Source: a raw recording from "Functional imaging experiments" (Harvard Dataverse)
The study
Two-photon imaging of one mushroom body output neuron type per fly (MBON03, MBON04 or MBON22) in 27 tethered Drosophila, each recorded in five 5-min trials before, during and after a period when a second fly may be present. Housing labels are inferred from file names.

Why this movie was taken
This adult female, head-fixed on an air-supported ball, was single-housed and never given a second fly (inferred from "iso-alone"). This is epoch 3 of 5, about 14 min after epoch 1 began; despite the file label "during", she is alone. Epoch 1 is her control. No timed stimulus; walking is not shown. Three panels show one field of MBON22 (MBON-calyx) neurites: top, GCaMP6s (green, calcium); middle, GCaMP6s dF/F, black (0 or less) to pale yellow (1.5 or more), F0 being each pixel's 20th percentile; bottom, tdTomato (magenta, calcium-insensitive). Single plane, 0.386 µm/pixel, orientation unknown; 300 frames, 1.00 s apart, each averaging 8 raw frames; rigidly aligned and smoothed, edges filled by reflection. Focal drift, deformation and bleaching are uncorrected, so changes shared with tdTomato may not be calcium. The authors excluded the first minute, over concern about laser-scanning onset.

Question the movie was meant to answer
Does MBON22 calcium signal change over five minutes in a fly kept alone, and if so where, when, and independently of tdTomato?

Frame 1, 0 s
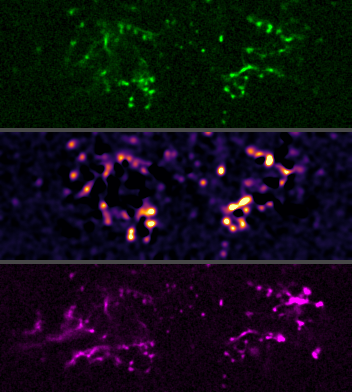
MBON22 (MBON-calyx, or MB-CP1) is an atypical mushroom body output neuron: its dendrites lie in the calyx, the posterior pedunculus and the ventral lateral horn, and its terminals reach the crepine on both sides of the brain [PMC4273437]. In the calyx, olfactory projection neurons and others excite Kenyon cells, so MBON22 is placed to pool activity where odour input arrives. Synaptic drive or spiking would let calcium in through receptors and voltage-gated channels, and GCaMP6s reports that with a lag. Which of these neuropils is in view is not stated, so the neurites could be dendrites or terminals. Epoch 3 asks whether the signal wanders over five minutes in a fly with no partner and no timed stimulus, so any change should reflect internal state, unrecorded walking, or slow drift in the preparation.

At the start, two groups of fine, beaded neurites carry GCaMP signal, concentrated in varicosities that probably hold synaptic sites. Many of these swellings and one short neurite exceed their own F0 strongly, some reaching the 1.5 ceiling. That could mean raised calcium, perhaps evoked by scanning onset in this excluded first minute. However, black gaps hug the bright beads, as expected if the neurites lie elsewhere or out of plane later, so displacement is equally plausible. Several thick tdTomato-rich branches on the outer sides show little GCaMP, suggesting low calcium there or unequal reporter expression; tdTomato's course over time will help separate calcium from movement.

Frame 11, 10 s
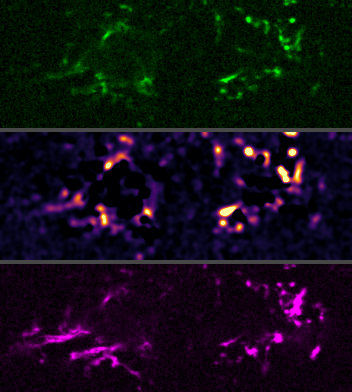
The brain itself probably shifted relative to the imaging plane between 8 and 10 s, so a different slice of the MBON22 arbor is now in view. For the first 8 s the beaded neurites hold nearly the same GCaMP signal, with only slight dimming of a few beads. Then many varicosities vanish and other processes appear in both GCaMP and tdTomato. Because tdTomato does not sense calcium, its matching rearrangement argues for movement, mostly in depth, not a calcium event. In other tethered-fly preparations, proboscis, gut or leg muscle contractions can push the brain this way; which acted here is unknown.

The intense dF/F on newly exposed neurites therefore mostly reflects structures absent from those pixels' F0. The steady signal before the jump also weakens the scanning-onset explanation for the initial high values and strengthens displacement. The thick outer branches now show more tdTomato but only faint GCaMP, so the imbalance persists; low calcium and unequal expression both remain possible.

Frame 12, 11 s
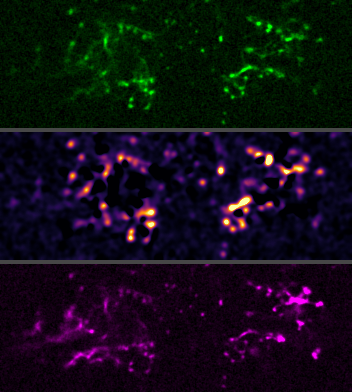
The brain has swung back to its starting position, so the displacement at 10 s was a transient of about two seconds and not a lasting change of plane. The bead pattern of the first 8 s returns in GCaMP and tdTomato together: the small ring of beads, the string of varicosities above it, the isolated beads between the two groups and the short bright process all reappear where they were. Both groups left and returned to a similar degree, so this was mainly movement of the whole tissue, mostly in depth. A brief muscle contraction could jerk the brain and release it this fast, although no muscle is in view.

The dF/F peaks also return to their earlier places and strengths, so they mark where the neurites sit relative to their later baseline and are not evidence of a calcium rise, although a small one could be hidden. Several thick outer branches remain tdTomato-rich and GCaMP-poor in both positions. The imbalance is therefore not peculiar to one slice, but low resting calcium, unequal reporter distribution or tdTomato-only neurites could all explain it.

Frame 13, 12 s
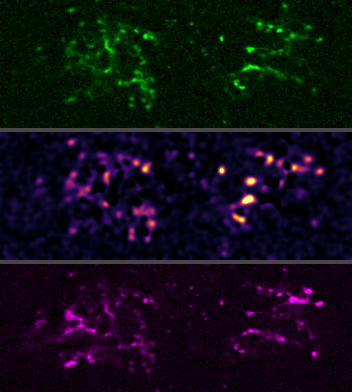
The brain now leaves its starting position, which it had regained at 11 s, and brings a new slice of the MBON22 arbor into view. Between the two groups, one isolated bead stays in both GCaMP and tdTomato while its neighbour fades from both. In one group, the ring of beads gives way to a short hook, a nearby swelling brightens in both reporters, and the short bright process extends into a longer bent neurite. In the other, a forked outer branch emerges in tdTomato and many inner beads give way to others. The paired changes favour displacement over calcium, and the weaker dF/F on the latter group's lower beads needs no fall in activity. Many landmarks persist, so this step is smaller than the jerk at 10 s.

Bead patterns that change this readily with depth suggest that some are neurites cut in cross-section, so my earlier reading of them as varicosities with synaptic sites was too confident. The forked branch carries only weak GCaMP, extending the reporter imbalance without explaining it.

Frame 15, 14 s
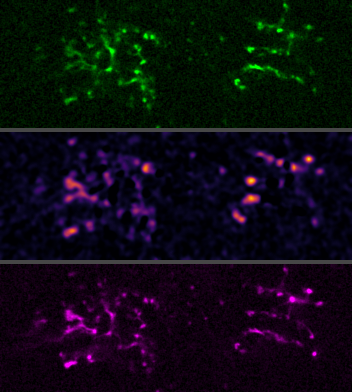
The brain is probably settling into a new position: the MBON22 arbor now changes more gradually, with most processes recognisable from second to second. The isolated bead between the groups fades from both GCaMP and tdTomato by 13 s, while the long bent neurite becomes continuous toward its outer end in both, so residual movement explains these changes.

The thick outer branches of the other group behave differently. A forked process and a short segment below it gain GCaMP over two seconds, and their dF/F now traces the tdTomato outline, although tdTomato there was already strong at 12 s and changes less. Calcium may therefore be rising in these branches, at a speed GCaMP6s could follow. A small depth shift, with unequal reporter distribution or saturated tdTomato hiding a matching rise, could look the same. Their visible GCaMP makes my earlier tdTomato-only explanation unlikely for these two processes.

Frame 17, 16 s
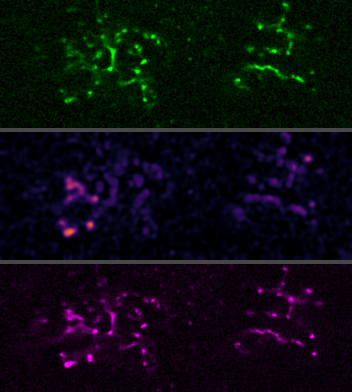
The brain has moved on to a position in which the MBON22 arbor lies in register with its own baseline. Across the fine neurites, the black gaps close and the hot spots of dF/F fade over two seconds, leaving weak, even values that follow whole processes. The long bent neurite stays bright in both GCaMP and tdTomato while its dF/F peak collapses, so the earlier peak there mostly reflected displacement rather than calcium leaving the cell. A remaining modest elevation is expected from a 20th-percentile baseline.

The thick outer branches are the exception: the forked process and the swellings below it keep high dF/F. The fork's GCaMP dims slightly, but only in proportion to its tdTomato, so its calcium signal is holding; in the larger swelling GCaMP still climbs while tdTomato is nearly steady. The GCaMP-poor outer beads of the other group stay raised relative to tdTomato as well. That supports the rise in calcium suggested at 14 s, now seen on both sides, although the tissue was moving at the same time and reporter mixing with depth could contribute.

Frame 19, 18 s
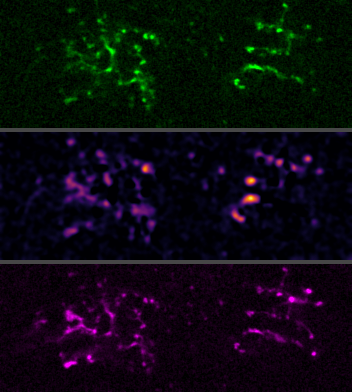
The brain is drifting away from the position it reached at 16 s, more gradually than in the 8–10 s jump, so my reading that it was settling was premature. The long bent neurite brightens toward its inner end and fades toward its outer end in both GCaMP and tdTomato, while a bead above it and the small hook below it become clearer in both. Faint beads also appear between the two groups. The strong dF/F building there through 17 and 18 s, with black gaps returning alongside, therefore mostly reflects displacement or tilt.

The thick outer branches behave differently: the fork and the swellings below it lose GCaMP and dF/F over two seconds, although their tdTomato stays strong and the fork's outline even sharpens. The outer beads of the other group lose GCaMP relative to tdTomato in step with them. A shared calcium rise, now partly decaying at a speed plausible for GCaMP6s, fits this better than movement. The parts where tdTomato is not saturated show the same fall, so saturation is not hiding a matching loss, but overlapping neurites with different reporter levels could still contribute as the tissue moves.

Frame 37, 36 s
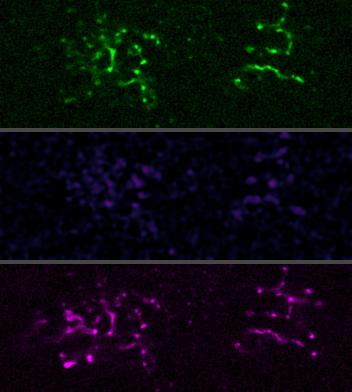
The MBON22 arbor has returned to the position of 16 s after the brain stayed displaced for about 15 s, so most dF/F change on the fine neurites in this interval is mechanical. Through 33 s the same inner-end hot spots and adjacent black gaps persist, waxing and waning together in both reporters as small tissue movements would make them. Between 33 and 36 s the hot spots collapse. In both GCaMP and tdTomato, the long bent neurite becomes continuous toward its outer end and the hook shrinks, as expected from movement rather than synchronous loss of calcium. The weak, even dF/F left on the fine neurites gives no sign of strong MBON22 activation.

The thick outer branches follow their own course. Relative to tdTomato, their GCaMP recovers briefly near 22 s, then declines over more than ten seconds and is already close to baseline by 34 s, while the displaced position is still held. The GCaMP-poor outer beads of the other group trace the same decline. Slow calcium clearance or fading synaptic drive in both sets therefore fits better than dependence on position, though movement adds jitter to the trace.

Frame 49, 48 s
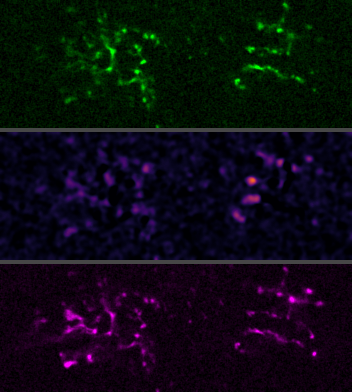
The brain is probably shuttling between two nearby positions, so the return I described at 36 s was only brief. Hot spots on the inner side of one neurite group are present at 38 and 40 s, gone by 42 s, weaker at 44 s, nearly lost at 46 s and strongest at 48 s, always on the same bead, hook and inner end of the long neurite. By 48 s those parts are clearer in both GCaMP and tdTomato, while the long neurite's outer part and the vertical process above it fade in GCaMP. This recurring pattern favours repeated movement, perhaps driven by muscle contractions, over local calcium events, although small transients could ride on it.

The thick outer branches do not simply follow these swings. Relative to tdTomato their GCaMP stays near baseline from 40 to 46 s, including moments when the inner hot spots are strong, and begins to climb only at 47–48 s. The other group's outer beads start to climb with them. Position alone therefore does not light these branches, and a new shared calcium rise may be starting, although the displacement at 48 s coincides with it.

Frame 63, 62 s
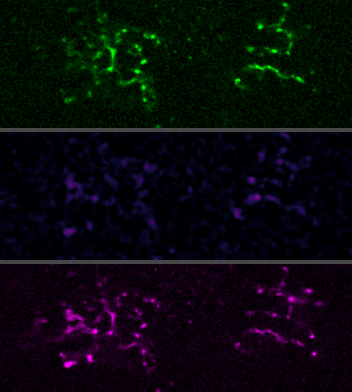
The thick outer branches now give the best case so far for a calcium rise in this recording. Their GCaMP dF/F climbs from 48 s to a peak near 53 s, tracing the fork and the swellings below it, holds until 56 s and drops to a faint remnant by 58 s. tdTomato there stays strong with nearly the same outline. At 53 s the tdTomato-rich, GCaMP-poor beads on the outer side of the other group brighten too, and they fall together with the fork. Shared synaptic input, or activity linked to movement, could probably drive both groups over several seconds. Saturated tdTomato is a poor alternative, because the unsaturated parts show the same doubling of GCaMP relative to tdTomato.

The inner hot spots, which mark displacement, weaken briefly at 53 s but otherwise persist to 59 s, then collapse by 60 s as the long neurite becomes continuous in both reporters. The thick branches thus lost their GCaMP while the brain was still displaced, which separates their fall from the movement. The fine neurites show no comparable rise. The outer-branch peak falls within the excluded first minute, so scanning onset cannot be dismissed, though its late timing makes that less likely.

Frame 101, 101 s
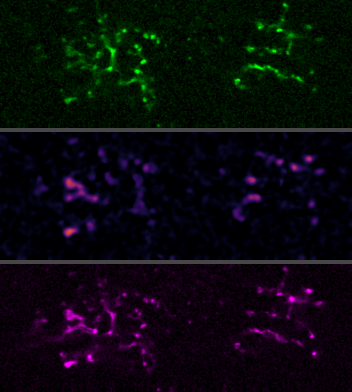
The thick, tdTomato-rich branches probably undergo two separate calcium rises, this time clear of the excluded first minute. The brain stays near its common depth, with the long bent neurite continuous throughout. GCaMP dF/F on the fork and the swellings below it is low through 75 s apart from a small, brief rise near 66 s, strong at 81 s, falling by 87 s and lowest near 92 s, then strong again at 101 s. In the other group, the GCaMP-poor outer beads brighten at all these times too. tdTomato keeps nearly the same outline, so displacement explains this less well than earlier changes. The recurrence strengthens the case made at 62 s and points to shared synaptic drive or a common state, perhaps linked to walking.

The bright fine neurites barely change relative to their tdTomato, which could mean separate compartments, or different cells with different resting calcium. The inner-end spots also strengthen at 101 s, and some fine tdTomato processes dim, so a small tilt is present. It does not account for the rise, because the swellings' tdTomato is steady even where it is not saturated.

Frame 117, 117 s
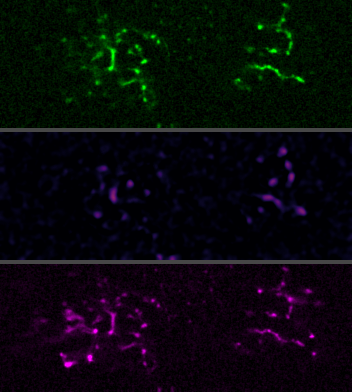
The thick, tdTomato-rich branches lose their GCaMP signal gradually, over about ten seconds. dF/F on the fork and the swellings below it is still strong at 104 s, weak by 106 s, slightly recovered at 108–109 s and nearly gone by 112 s. tdTomato in the swellings stays almost constant, so a calcium decline fits. The hook and the inner end of the long neurite, which mark displacement, fall and briefly recover in step. However, once GCaMP is compared with tdTomato that pairing largely disappears, leaving a nearly steady decline, so the movement rides on the signal and does not create it. The other group's outer beads fade a few seconds later, which could mean longer drive there or only noise in small, dim structures.

From 114 to 117 s, modest dF/F appears instead on the short vertical process, the long neurite's middle and outer end, and the curved process above it. The hook fades and the fork softens in tdTomato while an upper bead sharpens, so the brain has probably tilted or shifted the opposite way. A small calcium rise in the fine neurites is possible but not separable.

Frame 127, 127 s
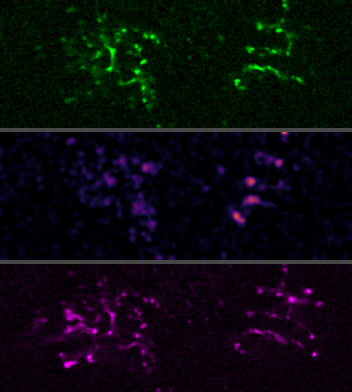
The brain passes briefly through its common depth, then swings between two displaced positions, so the shift I described at 117 s was short-lived. From 119 to 122 s the MBON22 neurites show only weak, even dF/F. At 124 and 125 s the hook, the inner end of the long neurite and the bead above it are strong again. At 126 s they vanish for one second while the vertical process and a spot where a neurite meets the field edge brighten in both reporters, and by 127 s the inner parts are back. The hook and bead become clearer in tdTomato too, and the long neurite's outer end dims in GCaMP, so movement explains most of this. Reversals within a second suit a muscle-driven jerk better than slow drift.

The thick outer branches stay low in dF/F throughout, although the fork sharpens in tdTomato. Displacement of this kind therefore does not by itself raise their GCaMP, which adds weight to calcium rises at 81 and 101 s.

At 127 s weak dF/F also spreads over the other group's fine neurites without an obvious tdTomato gain. A small calcium rise is possible, but blur from neighbouring depths could look similar.

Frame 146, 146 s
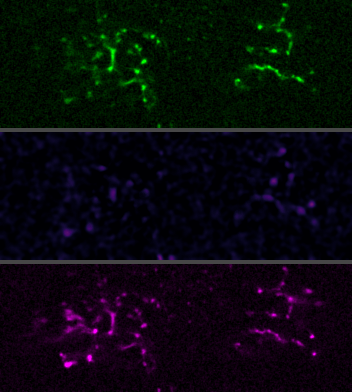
The thick, tdTomato-rich branches show their clearest probable calcium rise so far, lasting more than ten seconds. GCaMP dF/F on the fork and the swellings below it is near baseline at 127 s, raised by 130 s, sustained from about 133 s with a peak around 140 s, weaker at 144 s and mostly gone by 146 s. Over the rise, tdTomato in the swellings barely changes, including the parts where it is not saturated. Meanwhile the hook and inner end of the long neurite, which mark displacement, fade and return several times without moving the plateau. The other group's outer beads rise by a similar factor relative to tdTomato, consistent with shared input, a common internal state or a single labelled cell reaching both sides. A sustained plateau suggests prolonged drive rather than a brief burst.

The ending is less clean. By 146 s the fork softens in tdTomato and weak dF/F moves to the long neurite's middle and outer end, as at 117 s, so movement probably adds to calcium clearance. The swellings nevertheless lose GCaMP while their tdTomato stays strong. The fine neurites' weak signal at 127 s faded without joining this rise.

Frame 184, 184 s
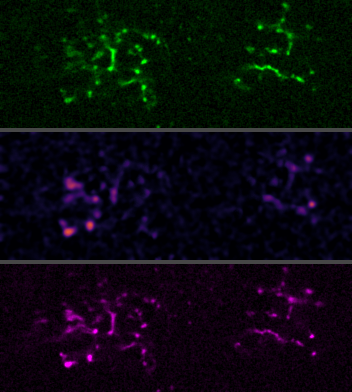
The thick, tdTomato-rich branches probably undergo two more calcium rises, and the first is well separated from movement. GCaMP dF/F on the fork and the swellings below it is lowest near 155 s, strong at 165–167 s, weaker through 171 and 176 s, then strong again at 184 s. At 165 s neither displacement pattern is prominent. At 184 s the short vertical process and the long neurite's middle are modestly raised too, whereas at 146 s that pattern accompanied dim outer branches. These branches therefore brighten in more than one tissue position. The fork's moderate tdTomato shows no matching gain, and neither do the unsaturated parts of the swellings, so saturation is not the explanation.

The other group's outer beads rise at both peaks, again suggesting shared drive, possibly from internal state or walking. The vertical process is instead most prominent at 159 and 178 s, between those rises. At 159 s the inner end of the long neurite is dim and its outer end bright in tdTomato as well, so a swing in the opposite direction to the early displacement explains it; at 178 s a small calcium change in the fine neurites is possible but not separable.

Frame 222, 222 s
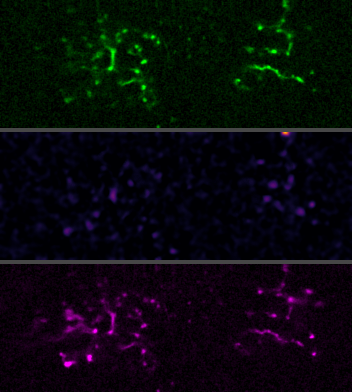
The thick, tdTomato-rich MBON22 branches go through another cycle of probable calcium rise and decay. Their GCaMP fades from 184 s, rebounds slightly near 190 s, and is at baseline by 195–199 s; it rises again at 209 s in the fork, the swellings below it and the outer beads of the other group, stays partly raised through 216 s and is a faint remnant by 222 s. The swellings lose GCaMP while their tdTomato stays strong, which favours calcium clearance over several seconds.

The short vertical process and scattered fine neurites peak at 197 and 217 s instead, but this is mostly movement. Between 215 and 217 s the inner end of the long neurite loses more than half its tdTomato while its outer end brightens in both reporters, and a similar change precedes 197 s. Relative to tdTomato the fine neurites change little at these times, so two compartments taking turns is not supported: the thick branches fluctuate while the fine neurites are carried in and out of focus.

The intense spot at 222 s, where a neurite meets the field edge, brightens equally in tdTomato, so displacement or edge filling explains it better than calcium.

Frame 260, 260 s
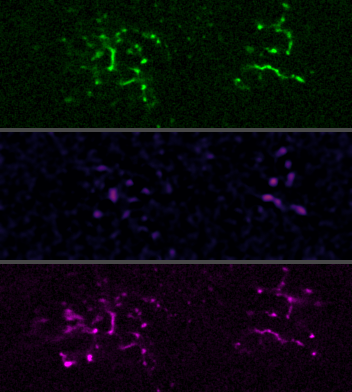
The thick, tdTomato-rich MBON22 branches undergo another probable calcium rise, lasting about twelve seconds. GCaMP dF/F on the fork and the swellings below it is modest at 228–231 s, near baseline at 235 to 241 s, strong from about 245 to 252 s, weak by 255 s and gone by 260 s, and the other group's outer beads follow. tdTomato in the swellings changes little through the peak, so drive lasting seconds followed by calcium clearance fits well. The fork is slightly softer in tdTomato by 260 s, so movement may add to the decline there.

The brain also makes short swings opposite to its early displacement, clearest at 237–240 s and 255 s. The short vertical process, the curved process and scattered beads then brighten in dF/F while the hook and the long neurite's inner end fade in both reporters, and the edge spot, gone at 228 s, returns at 240 s in both. The thick branches are dim in the first of these swings and still partly raised in the second, so their signal does not track it. Between swings the vertical process stays modestly raised, which could be slow calcium, a small sustained depth shift, or gradual loss of tdTomato against a steady GCaMP.

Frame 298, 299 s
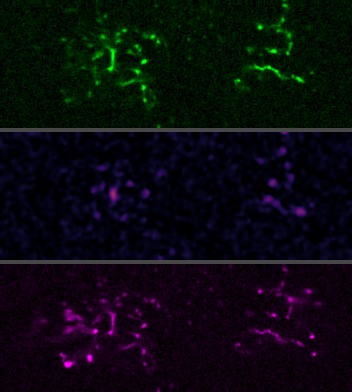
The thick, tdTomato-rich MBON22 branches fall silent for about twenty seconds and then undergo one last probable calcium rise. GCaMP dF/F on the fork and the swellings below it stays near zero from 260 to 282 s, starts to rise at about 284 s, holds a plateau from 288 to 296 s and is almost gone by 299 s, while their tdTomato changes little. The other group's outer beads do the same, again suggesting shared drive followed by clearance within seconds.

The fine neurites mostly report movement. The short vertical process is nearly lost at 272 and 279 s but strong at 275 s and again by 284 s, and the edge spot comes and goes in both reporters at 266, 273, 280–282 and 298 s, so the brain is still shuttling and slow calcium elevation in the fine neurites is weakly supported.

Overall, this lone fly shows recurring, seconds-long probable activity in the thick branches of both groups. The late rises are smaller than those before 190 s, and a slow drift has dimmed the hook and the long neurite's inner end in both reporters, so part of that decrease may be focus. Internal state or unrecorded walking could drive the activity; small movements alone do not account for it.

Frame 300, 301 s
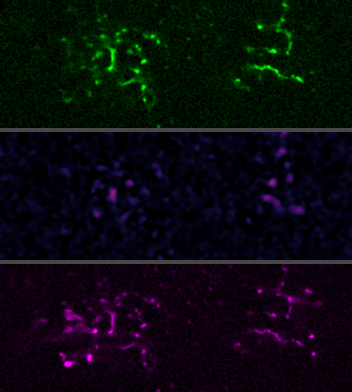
The MBON22 arbor stays essentially unchanged over these last two seconds, so the recording ends with the thick, tdTomato-rich branches near their baseline. Their dF/F remains close to zero while tdTomato keeps the same outline, with no sign that the probable rise at 293 s is restarting.

The fine neurites keep the modest dF/F already present at 299 s. The short vertical process brightens slightly at 300 s and falls back by 301 s, as does the spot at the field edge. GCaMP6s usually clears more slowly than this, so noise or a small tissue movement explains the flicker better than a calcium transient. The persistent weak signal could be slightly raised calcium or simply a position that differs from each pixel's F0; unchanged tdTomato at this scale does not separate them.

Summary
MBON22 has dendrites in the calyx, pedunculus and lateral horn and sends terminals to the crepine on both sides [PMC4273437]; GCaMP6s reports calcium entering as such neurites are driven. In this lone fly, movement dominated the fine neurites in the first minute. The brain jerked away at 9–10 s, was back at its starting position by 11 s, moved on to its common position by 16 s, was displaced from it until about 36 s, then shuttled until about 60 s. GCaMP and tdTomato rearranged together, so most of the intense early dF/F was mechanical.

Afterwards the arbor stayed near one depth, with a slow drift and brief swings. The thick, tdTomato-rich branches brightened in GCaMP near 15, 53, 80, 100, 140, 167, 184, 210, 247 and 290 s, each for roughly 7–16 s. From 53 s on, GCaMP relative to tdTomato rose about 1.4- to 2.4-fold above the preceding trough while tdTomato in the swellings stayed almost constant. The outer beads of the other group rose with them nearly every time. These are probably calcium rises followed by clearance, with the drive unknown. The bright fine neurites stayed within about 6% relative to tdTomato at those moments; their dF/F changes followed movement. By 301 s the thick branches were near baseline.

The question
Yes, in part. Calcium probably fluctuates in this isolated fly, in the thick, tdTomato-rich branches and the outer beads of both groups, as irregular rises every 17–43 s after the first minute. The fluctuation is largely independent of tdTomato: it appears where tdTomato is not saturated, and tissue position, judged from the tdTomato pattern, accounts for at most about a sixth of the signal in the larger swelling, against about nine-tenths for the hook and the long neurite's inner end. The fork is more affected by movement. The same branches fluctuate in this fly's epochs 1 and 2, also recorded alone, so it is not peculiar to this epoch. There is little sustained trend: the fine neurites' GCaMP falls only about 4% from 60 s to the end while their tdTomato falls about 14%, probably bleaching or drift, and the late rises in the thick branches are somewhat smaller. The fall from 0 s mostly reflects displacement. One alone fly cannot separate isolation, time or social effects.

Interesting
1. Fluctuation is confined to branches with high tdTomato but low GCaMP. They could have low resting calcium, so that modest influx gives a large relative change, or belong to another labelled cell than the fine neurites. The contrast is nearly certain, its cause is not. Single-cell labelling, and a saturating calcium challenge to compare reporter levels, would help.

2. The thick branches and the other group's outer beads fluctuate almost as one signal (correlation about 0.9 with no clear lag). This could mean shared input, a common state, or one cell reaching both sides, which MBON22's bilateral terminals would allow. The co-fluctuation is nearly certain, its origin a guess. Identifying the imaged neuropil, tracing single cells and silencing Kenyon cells would test it.

3. Large brain displacements cluster in the first minute, and smaller swings, some reversing within a second, continue to the end. Muscle contractions or settling to the laser could cause them, and activity may accompany them. The displacement is nearly certain, the cause a guess. Filming proboscis, abdomen and walking, with calcium-insensitive GFP controls, would separate these.

